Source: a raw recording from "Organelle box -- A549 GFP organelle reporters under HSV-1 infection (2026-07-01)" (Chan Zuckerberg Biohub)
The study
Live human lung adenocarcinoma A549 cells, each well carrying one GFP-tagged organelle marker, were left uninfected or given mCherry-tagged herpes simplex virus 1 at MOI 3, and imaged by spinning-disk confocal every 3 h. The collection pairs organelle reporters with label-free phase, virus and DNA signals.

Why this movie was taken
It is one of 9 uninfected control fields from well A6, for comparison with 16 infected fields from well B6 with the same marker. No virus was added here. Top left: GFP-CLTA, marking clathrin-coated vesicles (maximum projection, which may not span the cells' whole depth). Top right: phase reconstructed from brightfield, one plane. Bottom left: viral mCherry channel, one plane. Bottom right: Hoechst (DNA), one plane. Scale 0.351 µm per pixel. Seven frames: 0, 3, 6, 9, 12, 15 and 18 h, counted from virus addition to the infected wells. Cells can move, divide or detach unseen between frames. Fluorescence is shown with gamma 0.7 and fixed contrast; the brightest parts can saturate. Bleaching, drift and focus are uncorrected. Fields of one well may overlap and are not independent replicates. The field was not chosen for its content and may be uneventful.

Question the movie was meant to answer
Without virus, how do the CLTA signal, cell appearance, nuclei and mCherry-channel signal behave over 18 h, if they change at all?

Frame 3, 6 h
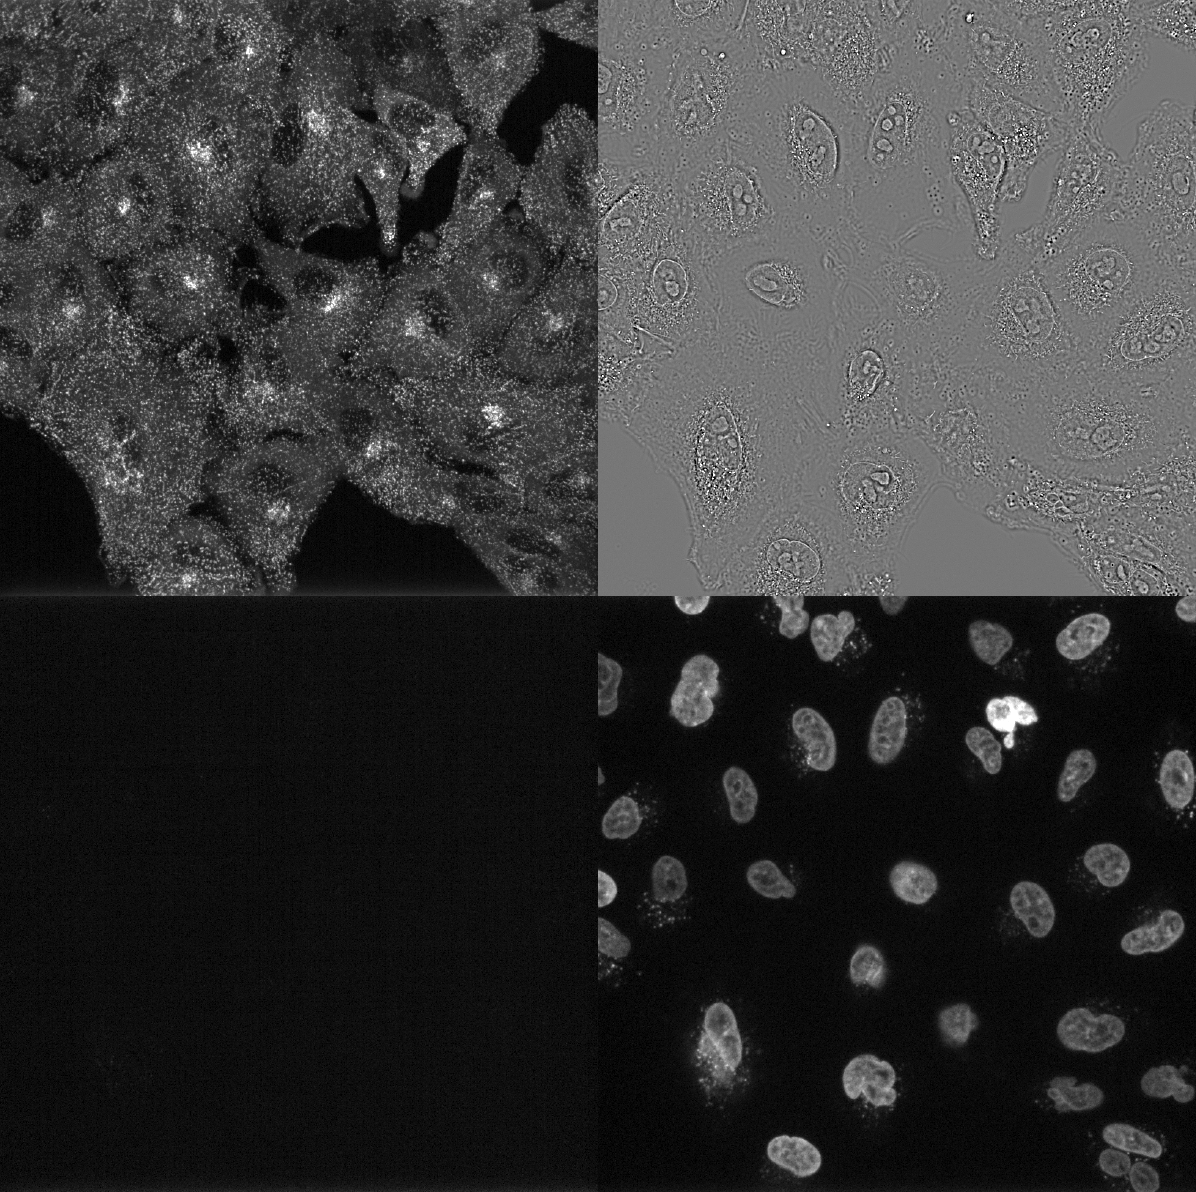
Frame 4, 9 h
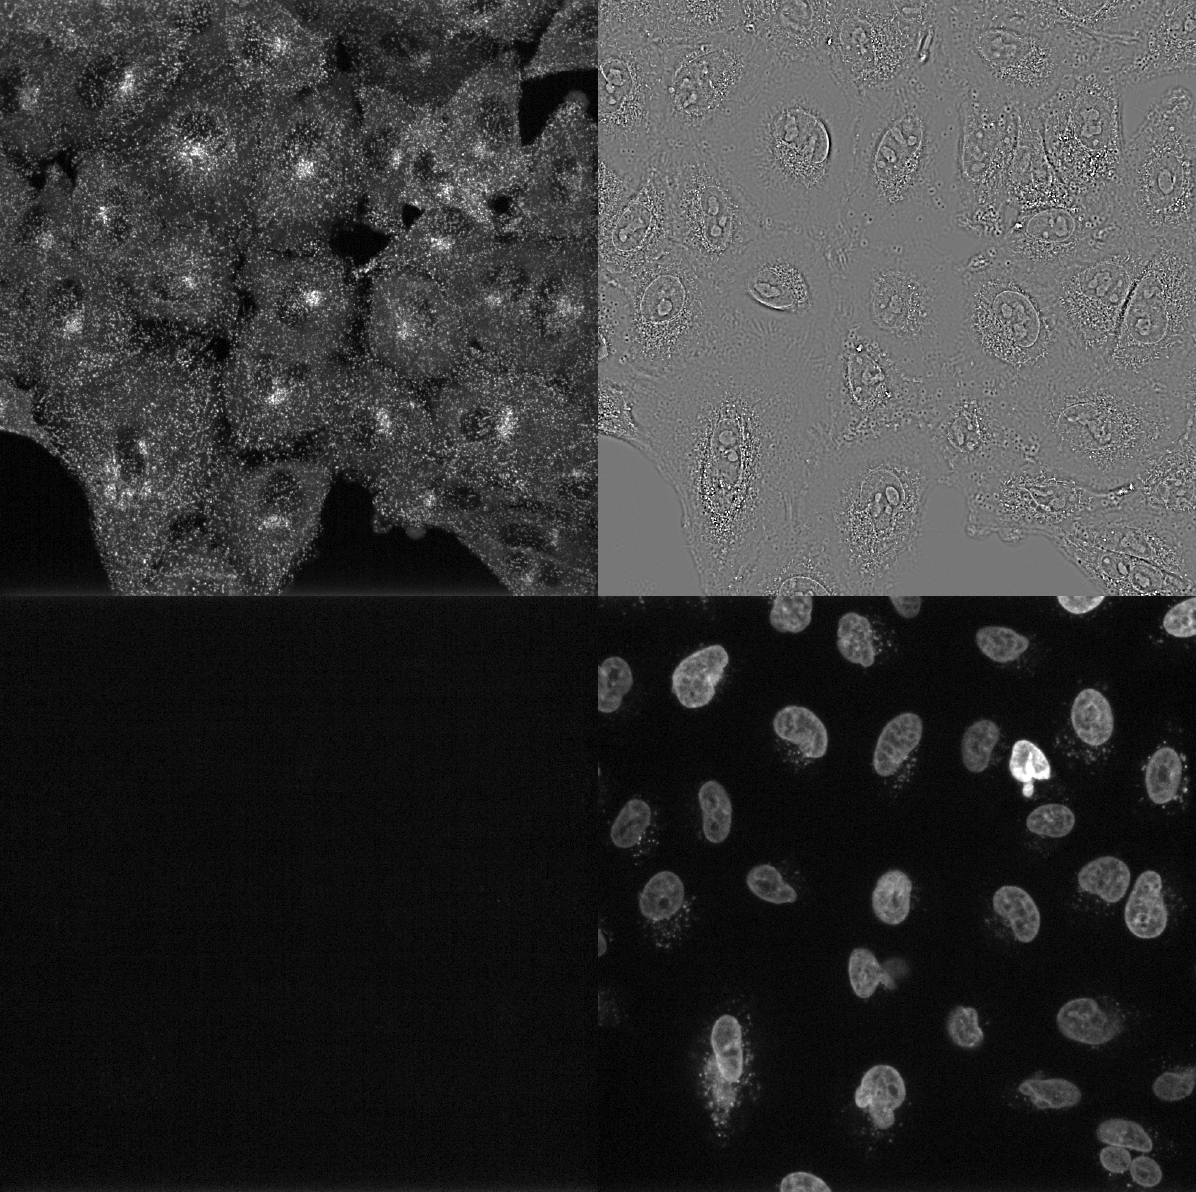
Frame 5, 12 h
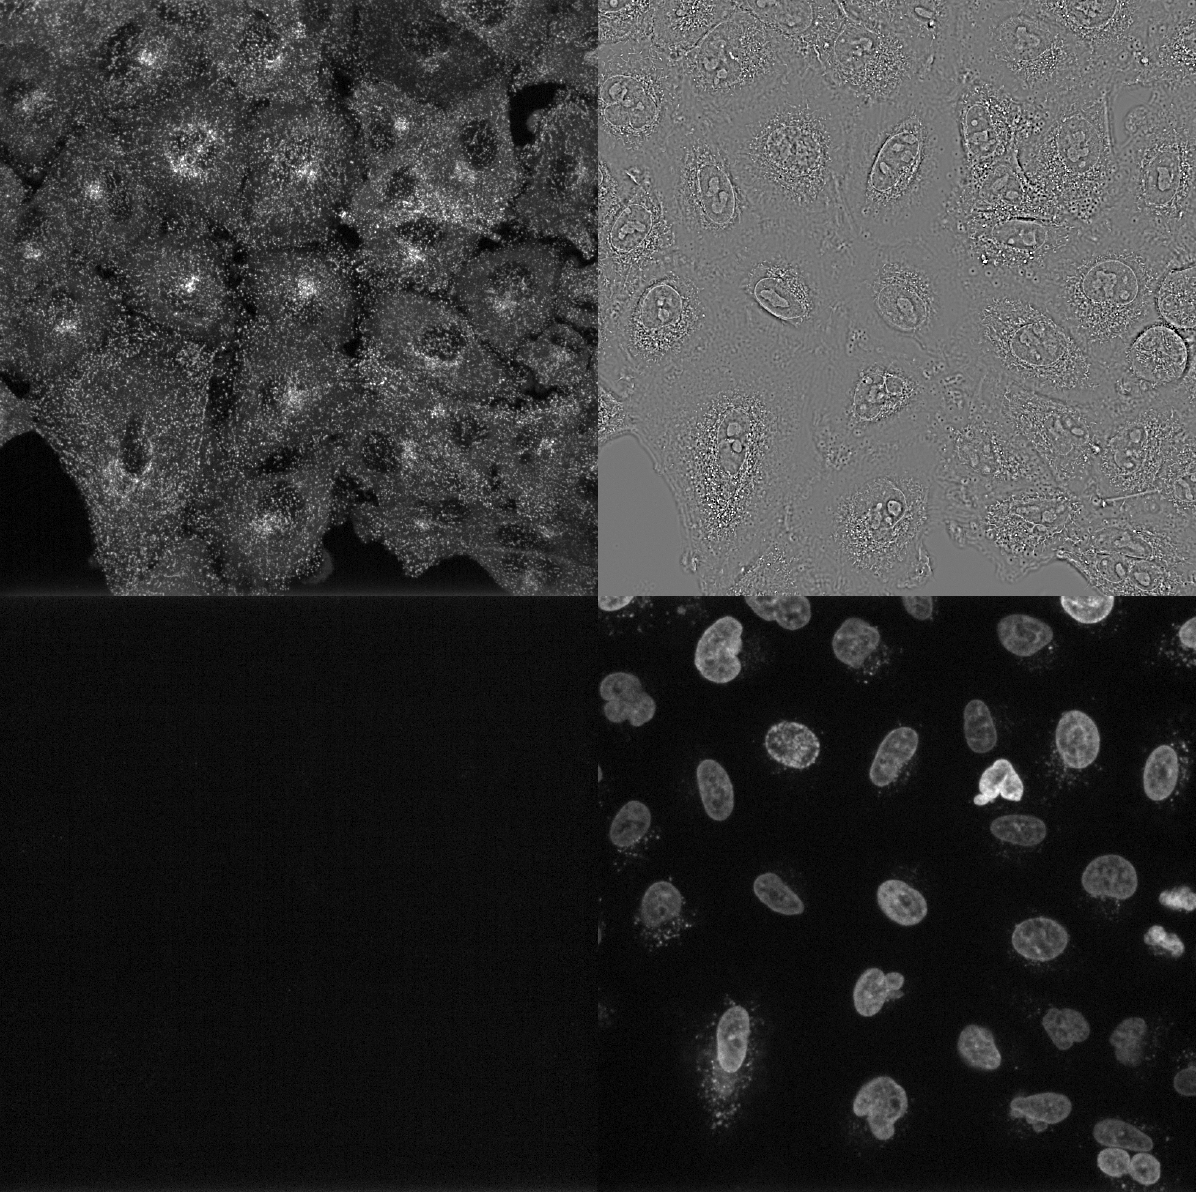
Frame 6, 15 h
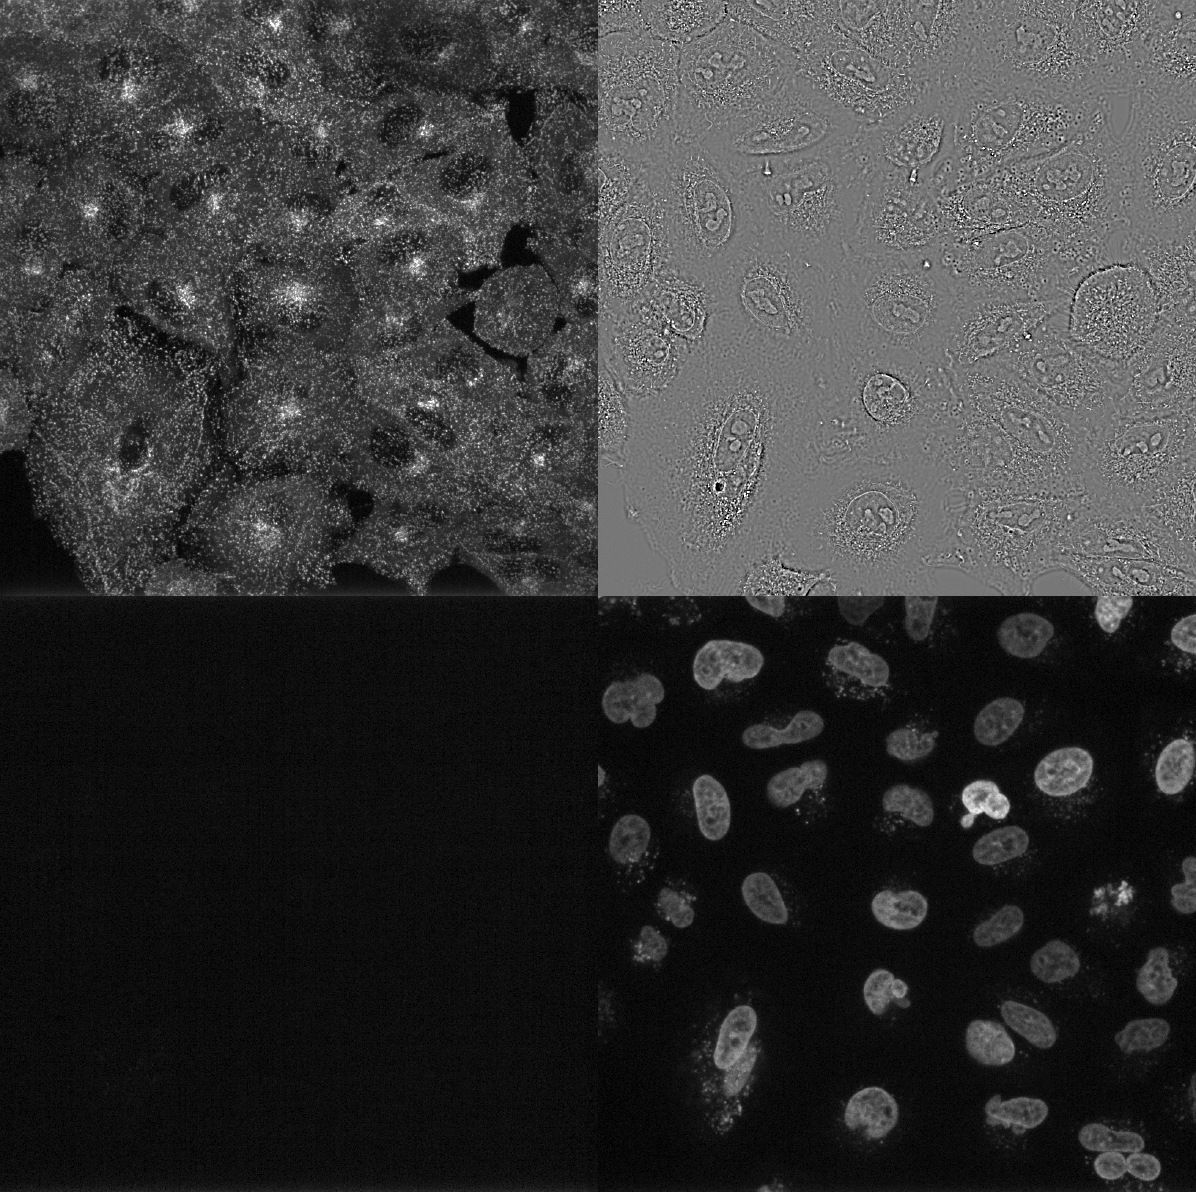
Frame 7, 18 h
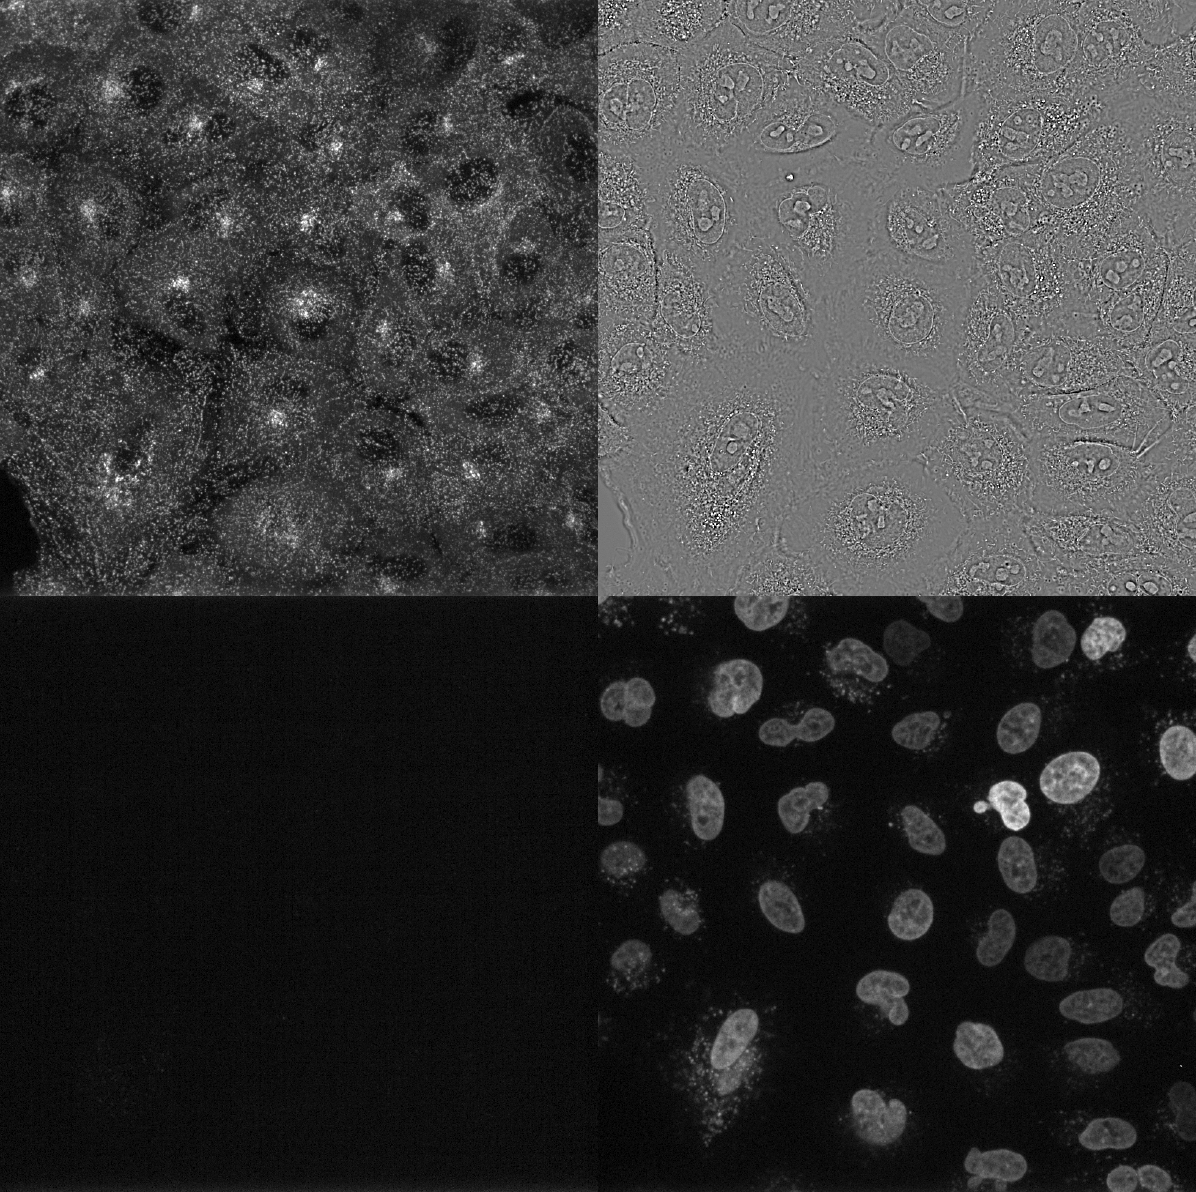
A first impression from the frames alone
A probable newborn daughter has a dumbbell nucleus with a lasting neck. Seen: the coarse granular nucleus at 12 h is followed by a dumbbell and a bent or kidney-shaped nucleus at 15 h, and the dumbbell keeps its neck at 18 h without clear narrowing. Both presumed sisters are irregular, which suggests a shared fault at mitotic exit and not only local squeezing of one. Established: merotelic or lagging chromosomes and incomplete envelope reassembly can give lobed daughters. Inference: the dumbbell could instead record an intranuclear chromatin bridge or a nucleus indented by the centrosome-Golgi complex.

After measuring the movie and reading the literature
Newborn dumbbell nucleus is notched at clathrin patch
After a cell divided, one daughter nucleus looked like a dumbbell whose waist sat beside the cell's dense patch of clathrin-coated vesicles; most notched nuclei in four uninfected fields face that patch too, although what causes the notch was not tested.

The cause of the dumbbell cannot be tested here: mitosis fell between frames, DNA is one plane, there is no centrosome, Golgi or lamin marker, and nothing was perturbed. The one infected field opened also failed to show clear alignment (22 of 55 notched nucleus-frames).

The observation itself is right. A cell in prophase-like condensation at 12 h is replaced at 15 h by a dumbbell nucleus and a bent one, with a probable midbody remnant between them at 15 and 18 h. The summed in-plane DNA signal is close to the parent's. The neck is about 5 um wide, does not measurably narrow, and is at least as bright as the lobes, so it is no thread-like bridge. Hoechst is not clipped here and no frame repeats.

The first reader leaned towards a shared fault at mitotic exit and offered indentation by the centrosome-Golgi complex as an alternative. Position favours the alternative. The dense CLTA patch lies at the dumbbell's notch in both frames (3 and 1 degrees), the sister's patch lies at her notch (8 and 11 degrees), and the mother was notched at her patch at 9 h. Over four uninfected fields of one well, 167 of 233 notched nucleus-frames face the patch and 14 of 233 face away. CLTA borrowed from another field gives 52-77 of 233, and the cell's own CLTA rotated gives 58, so projection and ring geometry do not create it. It holds in every one of seven frames and in compact single nuclei (122 of 170).

Evidence against is real. Sixty-six of 233 do not face the patch, and one control is weaker (30 of 50). Among hand-picked daughters with notches of 1 um or more it is 19 of 24. In field_A_6_0 one daughter is lobed at 9 h before a clear patch exists, so part of the shape may date from telophase. The notches do not all relax: of nine daughters measured at least twice, two became nearly smooth and one lost most of its notch, while others stayed or deepened; the dumbbell and sister persisted. The sisters' in-plane DNA ratio was 0.74-0.89 depending on threshold and time, which neither shows nor excludes missegregation.

Necked newborn nuclei recur in 2 of 3 other controls, so the dumbbell is not unique. No paper accompanies the data. The nearest paper opened shows newborn HeLa nuclei bending around spindle poles when Aurora A is inhibited (PMC12669695); what remains new is a count of alignment with CLTA in unperturbed A549. The deciding test is fast 3D imaging of DNA, lamin, centrosome and Golgi through mitosis, with microtubules depolymerised while the neck is watched.

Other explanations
1) Shared mitotic-exit fault (lagging chromosomes, faulty envelope reassembly), the first reader's lead: about 20%; not directly testable here. For: both sisters irregular and stayed so for 3 h; one A_6_0 daughter lobed before its patch is visible; sister DNA ratio below 1 (0.74-0.82 at 15 h, 0.84-0.89 at 18 h over thresholds, a check, one plane). Against: no separate micronucleus seen beside either; each sister's notch faces its own patch; the neighbouring pair was notched and then smoothed.
2) CLTA patch merely fills a hollow made otherwise (cell shape, neighbours, telophase curvature): about 8%; same static picture, so only timing or perturbation separates it.
3) Internal chromatin bridge between two half-nuclei: about 2%. Neck 4.6-5.1 um and as bright as or brighter than the lobes.
4) Two touching nuclei or a binucleate daughter: about 2-3%. Chromatin is continuous through the neck; no Z-stack.
5) Wrong lineage: about 2-3%. Phase body between the sisters and matching DNA sums speak against it.
A fold in Z over the patch would change neck depth only, and is compatible with the lead.

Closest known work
Nearest: PMC12669695 (passages opened). HeLa with Aurora A inhibited or depleted: NuMA persists at poles, and newborn nuclei bend around the pole. Same: newborn nucleus bent around a cell-centre structure. Differs: a perturbation; pole marker and not CLTA; not A549.
PMC4350100 (passages opened): HeLa YB-1 knockdown gives lobulated G1 nuclei, reduced by low nocodazole. Same: post-mitotic lobing linked to microtubules. Differs: knockdown, no membrane patch.
PMC7290758 (passages opened): RPE1, compact Golgi at the centrosome in G1. Same: compact hub. Differs: no nuclear-shape link in passages read.
PMC13761373 (passages opened): MEF blebs form within 12 h of mitosis and are plastic. Differs: blebs, actin confinement.
PMC10308086 (passages opened): lamina-excess shape model; nothing on cell-centre notches in passages read.
PMC4113106, PMC8834581 (abstracts only): centrosome-Golgi reviews.
Left as new: only the count of notch-to-CLTA-patch alignment in unperturbed A549. A hollow beside the cell centre is familiar cell-biology knowledge.

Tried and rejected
Neck narrowing: 0.3-0.5 um, about one pixel, not claimed. Chromatin thread: rejected on neck width and brightness. Unequal DNA inheritance: sister ratio 0.74-0.82 then 0.84-0.89, one plane, neither shown nor excluded. Alignment as a geometry artefact of projection, ring or mask: mismatched-field and rotated CLTA give 52-77/233 and 58/233 against 167/233 real. Alignment as repeated counting: holds in each of seven frames. Infected replicate: came out against, 22/55 same side, 13/55 opposite; infection and weaker patch contrast (2.1-2.4) confound it. General recovery within 3 h, claimed in my first draft, is withdrawn: the daughters are mixed. Shallow notches (<1 um) align less, 46%. By subgroup, A_6_7 deep notches aligned in only 3/7 and its 1-1.5 um notches in 39%. The A_6_7 dumbbell scored 130 deg automatically, against alignment; by eye its patch sits in its other notch. Other daughters off the rule: C d1 154 deg, D d1 49 deg, D d2 85 deg. Daughters were hand-picked, so no frequency is claimed. Ten searches found no direct match.

